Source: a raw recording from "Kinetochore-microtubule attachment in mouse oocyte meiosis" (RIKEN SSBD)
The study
The authors ask how the stability of kinetochore-microtubule attachments is regulated in space and time during meiosis I in mouse oocytes, considering bivalent stretching, Aurora B/C kinase and kinetochore phosphorylation.

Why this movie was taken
It is one of several recordings of oocytes expressing the same two kinetochore markers, filmed at different stages; the folder name places this one in the first 5 h of meiosis I, but the exact stage at the first frame is not recorded. No drug or other treatment is stated; "Nuf" in the file name is unexplained (possibly Nuf2, unsure). Left panel: Hec1-mEGFP (green, outer kinetochore) and tdTomato-CENP-C (magenta, inner kinetochore), a maximum projection of 17 planes 1.5 µm apart, so depth is lost and separate spots can overlap. Right panel: transmitted light, middle plane only. Field 27 µm, 0.060 µm per pixel; 14 frames about 19.5 min apart, 0 to 253.2 min from the start of filming. Four frames are missing and black. Images are smoothed, gamma 0.8, with fixed contrast per channel; bleaching is uncorrected. Whole-field jumps are probably re-centring. The long interval prevents following individual spots reliably.

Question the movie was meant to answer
Where are the outer and inner kinetochore markers over this period, and how, if at all, do their signals and arrangement change?

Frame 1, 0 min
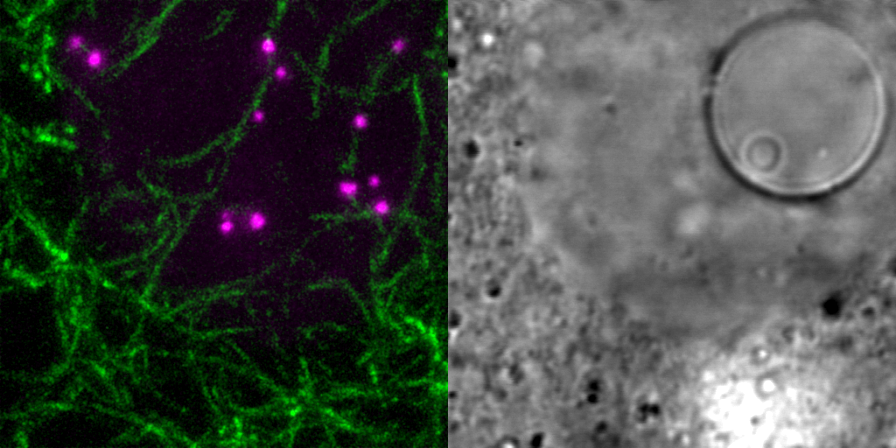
This mouse oocyte is still in prophase I arrest, with its nucleus (the germinal vesicle) apparently intact: transmitted light shows a smooth nuclear region containing a large round nucleolus with a vacuole, set against granular cytoplasm. Mouse oocytes carry 20 bivalents, paired homologues joined by crossovers. After nuclear breakdown, each homologue's sister kinetochores normally act together to bind microtubules. CENP-C anchors the inner kinetochore to centromeric chromatin, while Hec1, part of the Ndc80 complex, forms the outer microtubule-binding layer. Aurora B/C phosphorylation of such outer components weakens attachments; the study asks how they become stable, and this movie asks where and when the two layers come together.

At present they are apart. CENP-C marks about a dozen discrete centromere spots, several clustered, plus a faint nucleoplasmic haze. These spots show no clear Hec1 signal, so outer kinetochores have probably not assembled. Hec1 instead decorates a branching cytoplasmic network, densest outside the nucleus. These filaments are most likely microtubules, bound directly by Hec1 and perhaps favoured by its overexpression. Strands crossing the nuclear area probably lie above or below it in the projection, so their apparent contacts with centromeres are not evidence of attachment.

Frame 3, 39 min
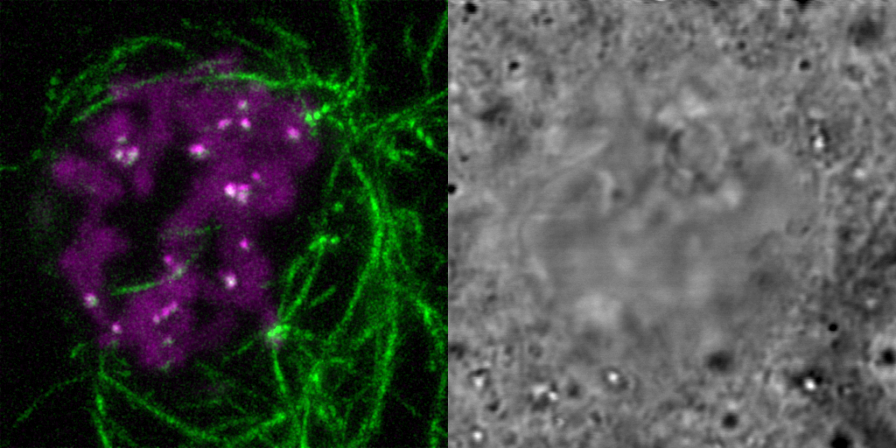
The oocyte has resumed meiosis: the large nucleolus has dissolved, leaving at most a small grainy ring, and the smooth nuclear region now has only an irregular, patchy border with the granular cytoplasm. Germinal vesicle breakdown is therefore under way, though faint curved lines at the border may be envelope remnants.

Most CENP-C spots now carry Hec1, so outer kinetochores have begun assembling on the inner layer. Diffuse Hec1 is still scarce between the chromosomes, so the kinetochores have captured Hec1 before any free pool there becomes obvious. A leakier envelope probably helps Hec1 arrive, but in a sister oocyte filmed the same way Hec1 was on the centromeres while the nucleolus was still intact. Loading therefore need not wait for the nucleus to dissolve, and rising Cdk1 activity may be part of the trigger.

CENP-C also coats thick, lobed chromatin masses, probably condensing bivalents gathered together; this broad signal likely reflects excess CENP-C binding DNA along the arms. Hec1-decorated filaments, presumably microtubules, now bundle around the chromosomes, most heavily on one side, with a few crossing the mass. No bipolar spindle is visible, and the projection cannot show whether the crossing filaments attach to kinetochores.

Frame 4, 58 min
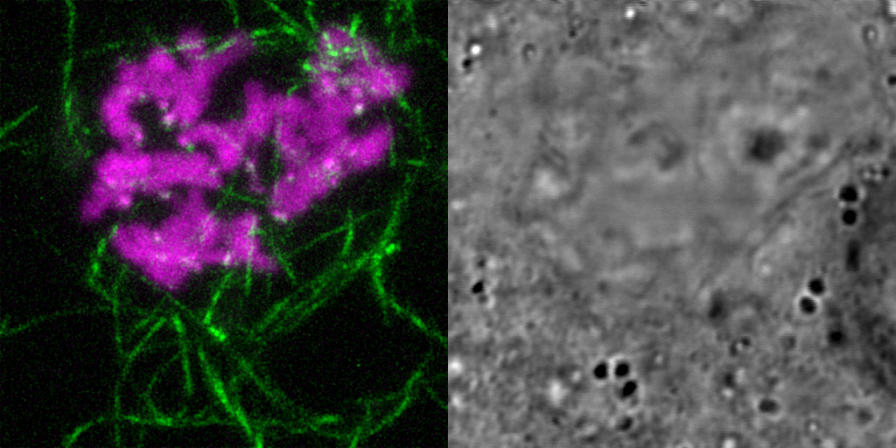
The bivalents are condensing: over about 20 minutes the diffuse chromatin lobes have become sharply bounded, thick rods and loops separated by clear gaps, though individual bivalents still cannot be counted. CENP-C along the arms is about two and a half times brighter despite uncorrected bleaching. Compaction would concentrate bound protein, and more CENP-C may also have loaded from the cytoplasm after envelope breakdown. This signal now largely masks the centromeric CENP-C foci, so their lower contrast does not show loss from kinetochores.

Small spots carrying Hec1 persist, several at chromosome tips or edges, as expected for mouse centromeres near chromosome ends. The outer kinetochore layer therefore seems to be retained. Diffuse Hec1 has also entered the gaps between chromosomes, which were dark at 39 min, so a free or weakly bound pool now surrounds the kinetochores.

The heavy filament bundle along one side has thinned, while finer Hec1-decorated filaments, presumably microtubules, reach into gaps and overlie chromosomes, with short ones crowded at one corner. Microtubules are probably reorganising around the chromosomes, but no bipolar spindle or aligned chromosome arrangement is visible, and attachment remains unproven.

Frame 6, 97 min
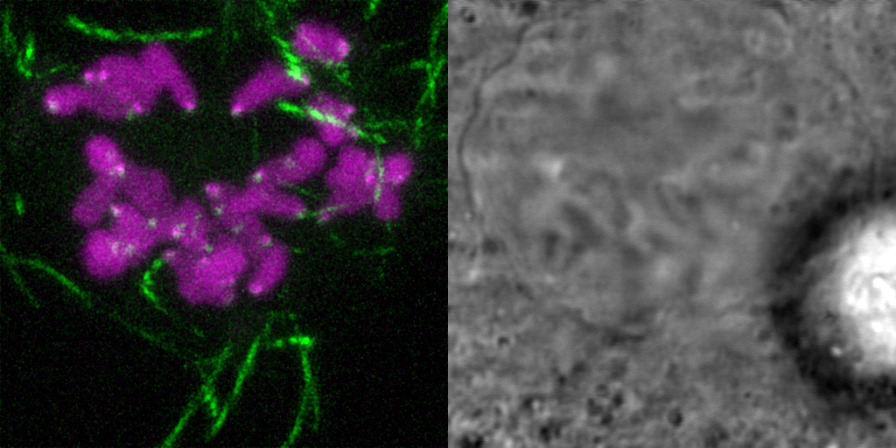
The bivalents have condensed further and individualised: over this 39-minute gap the thick rods and loops have become shorter, smoother, blunt bodies, several standing alone at one side, though the main cluster still overlaps too much to count.

Diffuse Hec1 is now severalfold higher among the chromosomes than in the cytoplasm away from them, including the clear area between the chromosomes. It may bind fine, unresolved microtubules or simply collect where organelles are excluded. In other work microtubules at this stage form an apolar ball with chromosomes moving over its surface (PMC12457643); this arrangement would fit, but no fibres or poles are visible.

Compact CENP-C foci stand out at many chromosome tips, many paired with Hec1, so both kinetochore layers persist. Arm-wide CENP-C has dimmed by about a quarter while the clearest foci have not, so bleaching alone is a poor explanation; excess CENP-C is probably leaving the arms, which also unmasks the foci.

Hec1-decorated filaments, presumably microtubules, are sparser around the chromosomes, leaving short thick bundles, some crossing bivalents at one side. Disassembly, bleaching or a shifted imaging volume could contribute. A thin, wavy border around the chromosome region shows that probable envelope remnants linger.

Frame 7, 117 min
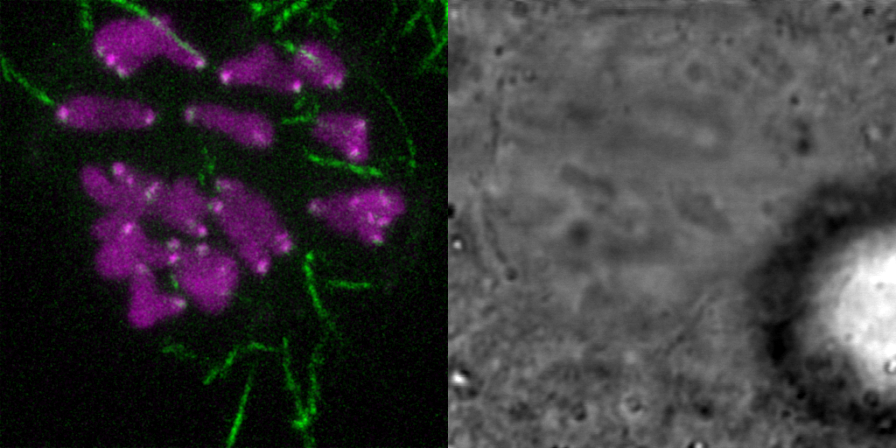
The bivalents have individualised further and spread apart, and their paired architecture can now be read. Several are separate, elongated bodies with a compact CENP-C focus at or near each end, as expected when mouse homologues, whose centromeres lie near chromosome ends, are held together by a crossover along their arms. Nearly all the clearest foci also carry Hec1, so both kinetochore layers remain together at the probable homologue ends.

A few bivalents lie roughly parallel, which could reflect early microtubule pulling. However, a condensed rod-shaped bivalent has this form without tension, and no Hec1-decorated bundles link the ends to opposite poles, so stretching or biorientation is not shown. One filament runs along a bivalent to its tip, but projection leaves attachment uncertain.

Bivalents now also lie within the formerly clear centre, in projection. Diffuse Hec1 stays concentrated around the whole group, well above the outer cytoplasm. Chromosome-arm CENP-C has dimmed again, by about a quarter, while its kinetochore foci hold their contrast. That points to release of arm-bound protein more than to bleaching, which should dim both. The envelope-like border is fainter, with one wavy stretch left.

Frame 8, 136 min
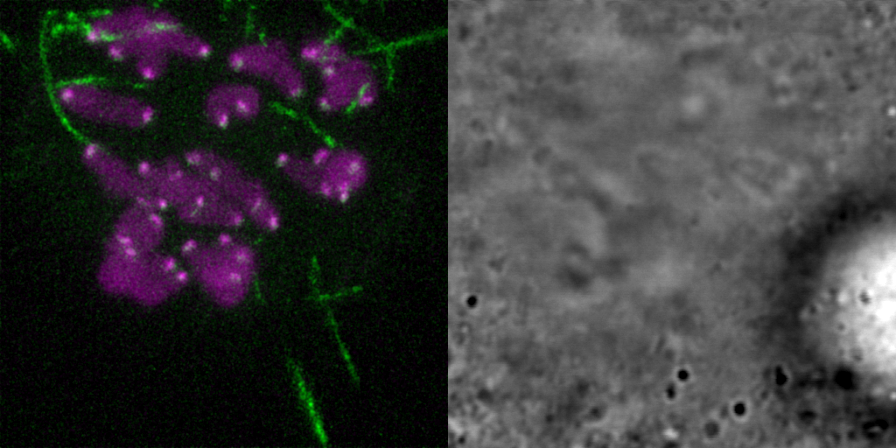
The bivalents are still rearranging without a visible spindle to order them. The roughly parallel alignment at 117 min has loosened, weakening the hint of early pulling. One bivalent is now a horseshoe with both kinetochores near the same side, a shape that argues against its homologues being stretched apart, although the interval prevents matching it to an earlier rod.

Both kinetochore layers persist. Compact CENP-C foci stand out more clearly because the arm-wide signal fades while the foci keep their strength. This is best read as loss of excess CENP-C from the arms, not new loading at kinetochores. Hec1 and CENP-C are slightly displaced at many tips, but the shift favours one direction whichever way the kinetochore faces, so it probably comes from channel misalignment and does not resolve the two layers.

Hec1-decorated filaments, presumably microtubules, have changed layout and are sparser on the side below the main chromosome cluster. A long curved one now runs along the cluster's edge to a bivalent tip, possibly contacting its kinetochore, but projection leaves this unproven. Diffuse Hec1 continues to fill the chromosome region, with a clearer lower limit. The envelope-like border is no longer distinct.

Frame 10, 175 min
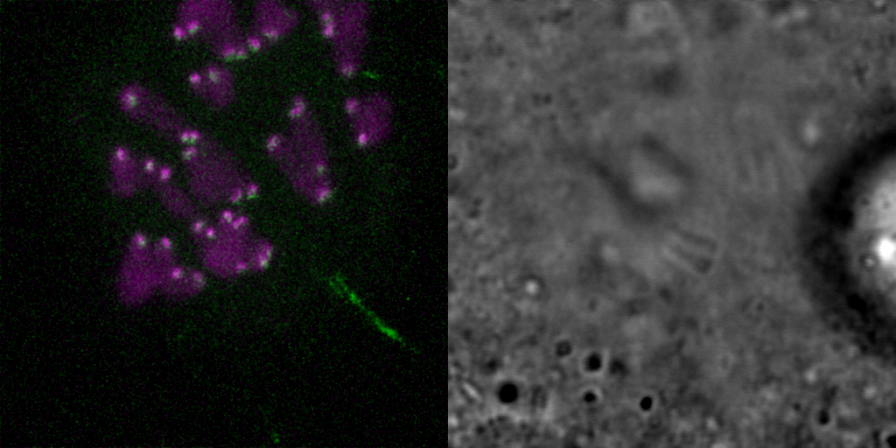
The oocyte has cleared most Hec1-decorated filaments, presumably microtubules, from around its bivalents, while Hec1 stays at the kinetochores. The long filament bordering the cluster at 136 min is gone; one frayed bundle lies outside it, with small fragments elsewhere. Bleaching alone would not spare the kinetochores, whose Hec1 signal is unchanged, although a shifted imaging volume could contribute. Microtubules may have disassembled, or Hec1 may have left them: phosphorylation by Aurora kinases weakens its microtubule binding (PMC7054225).

Missing filaments do not mean that microtubules are absent. Diffuse Hec1 now marks a rounded zone, about 20 µm across, that holds most of the visible bivalents, with the surrounding cytoplasm much darker. This is probably a forming spindle region with fibres too fine or crowded to resolve; free Hec1 filling an organelle-poor space is the alternative.

Both markers form distinct signals at many tips. Some twin foci could be sister kinetochores, but neighbouring bivalents overlap in projection. Several elongated bivalents share a diagonal tilt, perhaps early ordering by microtubules, yet others differ and no equatorial plate or clear pair of poles is visible. The cluster's upper part is cut off, so bivalents cannot be counted.

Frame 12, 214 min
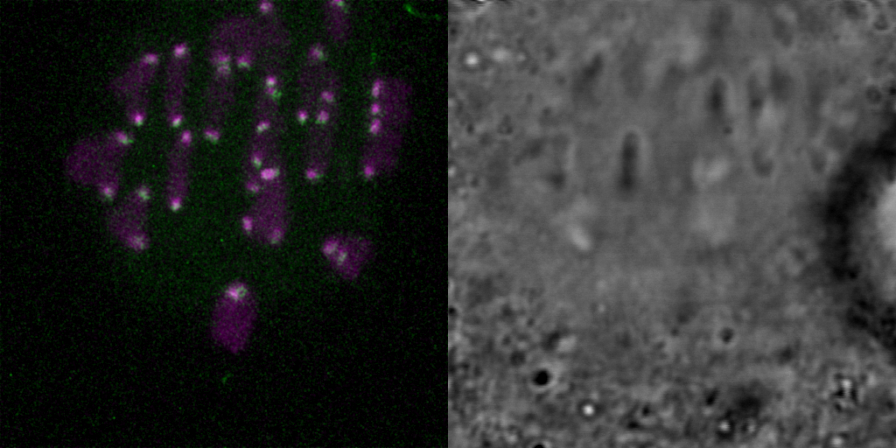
The bivalents have come under a common ordering force, most likely a bipolar spindle. Most are now slender rods lying parallel, with kinetochores at opposite ends, as expected when homologues are pulled toward opposite poles. The tilt at 175 min may have been an early stage of this. Bivalents remain staggered along the shared axis, some nearly end to end, so they have not congressed into a metaphase plate. The clearest rods span about 4 to 5 µm between kinetochores and are narrower than before, so tension is plausible but unmeasured.

Diffuse Hec1 fills a bounded zone about 18 µm wide around them, the probable spindle, though its fibres are not resolved. At both flanks, chromosomes lie with kinetochores along the zone's rim and arms bulging outward. These kinetochores are spread along the shared axis, as expected for bivalents bioriented on the spindle surface.

Two other bivalents lie at the end of the zone, both with kinetochores toward the main group and arms pointing away, one with its arms beyond the Hec1 zone. They may be mono-oriented near a pole.

CENP-C and Hec1 both persist at kinetochores, while microtubule attachment is inferred from the order alone.

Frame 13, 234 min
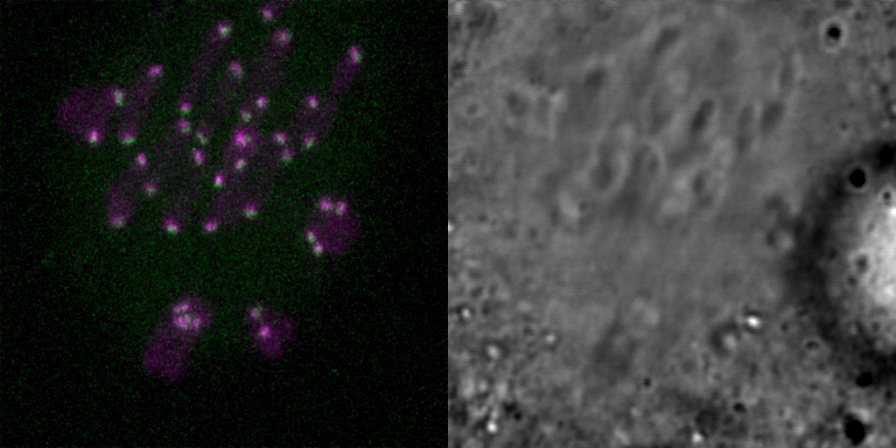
The spindle-like order has held: most bivalents remain parallel with kinetochores at opposite ends, even though their shared axis has turned by about 15°. Turning together suggests they are held in one framework, probably a spindle, but rotation of the whole oocyte could look the same. Transmitted light shows the tilted rods in a smooth zone clear of granules, and diffuse Hec1 fills much the same zone, as expected if a spindle excludes organelles.

The clearest kinetochore-to-kinetochore spans are about 4 µm, with one near 5 µm, much as at 214 min, so no general stretching is shown. Bivalents are still staggered, and no metaphase plate has formed.

At the group's side, one bivalent has two pairs of kinetochore foci about 2 µm apart along the zone's rim and its arms bulging outward. This suggests biorientation at the spindle surface, and the twin foci in each pair are probably separated sister kinetochores; a similar bivalent bulges from the opposite flank. Two others lie at the end of the zone with kinetochores toward the group and arms away, so they are probably still mono-oriented near a pole.

Hec1 and CENP-C still mark the kinetochores together, and arm CENP-C has nearly stopped fading.

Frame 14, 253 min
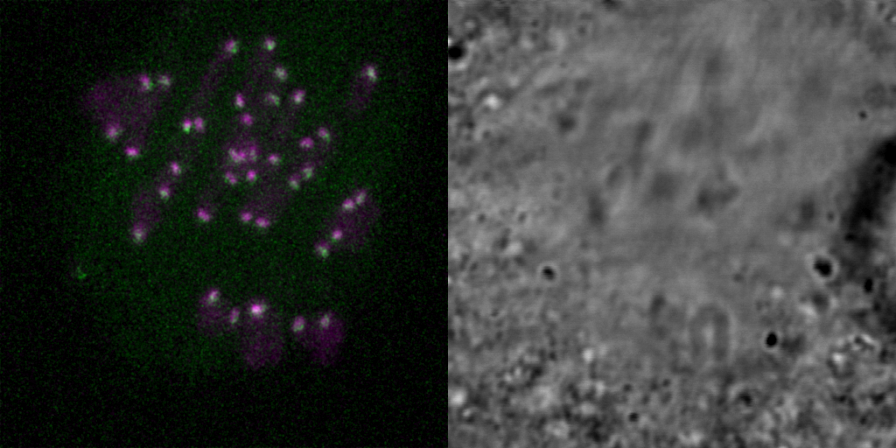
The probable spindle's order persists, but bivalents are still being sorted. Most remain parallel and staggered, and their shared axis has turned a little further the same way, by roughly 5-15°. No metaphase plate has formed. One clear rod spans about 5.4 µm, while others remain near 4 µm, so stretching is not general.

The bivalent at the group's side now has its two kinetochore pairs spread more clearly along the shared axis, with its arms bulging outward. On the opposite flank another chromosome mass also bulges outward from kinetochores along the rim. Both suggest biorientation at the spindle surface. Three others lie beyond the group, one more than before in that area, with kinetochores inward and arms outward. The middle one appears in transmitted light as a U whose closed end carries the kinetochores. They are probably mono-oriented near a pole; the extra one may have moved or entered the imaged volume.

Hec1 and CENP-C remain together at kinetochores. Hec1 filaments are largely gone, but diffuse Hec1 fills a well-bounded oval about 18 µm across, containing the ordered group with the outliers at its end. This is probably the spindle region, although individual fibres remain unresolved. Attachment stability remains untested.

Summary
In meiosis I, Hec1 must assemble on CENP-C-marked centromeres before microtubules can pull homologues apart. At 0 min this arrested mouse oocyte kept the two separate: CENP-C marked centromeres in an apparently intact nucleus, while Hec1 lined probable cytoplasmic microtubules. By 39 min meiosis had resumed, the large nucleolus was gone and Hec1 was on most centromeres, though possible envelope remnants lingered to 117 min. CENP-C also coated the chromatin, brightest at 58 min, as it condensed into thick rods and loops. From 97 to 136 min, bivalents shortened and individualised, with kinetochores at their ends but no lasting order. Hec1 filaments were largely gone from around them by 175 min, but diffuse Hec1, seen among the chromosomes from 58 min, stayed and became a bounded zone, probably the forming spindle. By 214 min most bivalents lay parallel in it with kinetochores at opposite ends, implying a bipolar spindle, although its fibres were not resolved. The shared axis turned about 15° by 234 min and a little further by 253 min. At 253 min bivalents were still staggered, without a metaphase plate, and several probably remained mono-oriented.

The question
Partly answered. CENP-C is at centromeres throughout; Hec1 shows no clear signal there at 0 min, is on most by 39 min and persists to 253 min. The unavailable intermediate frame prevents finer timing. Hec1's filament pool declines, nearly gone by 175 min, while its diffuse pool stays around the chromosomes. CENP-C's arm-wide pool peaks at 58 min and falls about fivefold, with little fading after 214 min; its kinetochore foci do not fall with it. Kinetochores are scattered at 0 min, mark ends of separate bivalents by 117–136 min, and become ordered into parallel opposed pairs at 214–253 min. Overlap, fixed contrast and uncorrected bleaching prevent judging absolute kinetochore amounts, and a constant channel offset prevents measuring inner–outer distances. Most opposed kinetochores stay about 4–5 µm apart, so general stretching is not shown; attachment stability and phosphorylation are not tested.

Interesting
1. Hec1 leaves long filaments but stays at kinetochores and in a bounded zone around the bivalents as order appears (58–214 min). Phosphorylation may release it from cytoplasmic microtubules, those filaments may disassemble, or microtubules may be rebuilt inside the zone. The redistribution is fairly secure; its cause is not. Clearing is not a strict requirement for order, since a sister oocyte kept long peripheral filaments while its bivalents lay parallel. Image tubulin simultaneously and compare non-phosphorylatable Hec1 or Aurora B/C inhibition.

2. CENP-C floods chromosome arms after nuclear breakdown, then retreats to centromere foci, and three sister oocytes show the same decline. Because the foci keep their strength, bleaching alone is unlikely unless kinetochores are continually resupplied. Excess protein may bind chromatin nonspecifically, or arm binding may be regulated. Test endogenous tagging, lower expression, DNA-binding mutants and photobleaching recovery with a stable chromatin marker.

3. Position in the probable spindle goes with orientation (214–253 min): bivalents at its end keep kinetochores inward and arms outward, while those at its flanks spread kinetochores along the rim and bulge their arms out. These may be mono-oriented bivalents near a pole and bioriented ones on the spindle surface. The arrangement is clear; attachment is only probable. Faster three-dimensional tracking with tubulin and pole markers, plus cold-stable fibre staining, would test this.

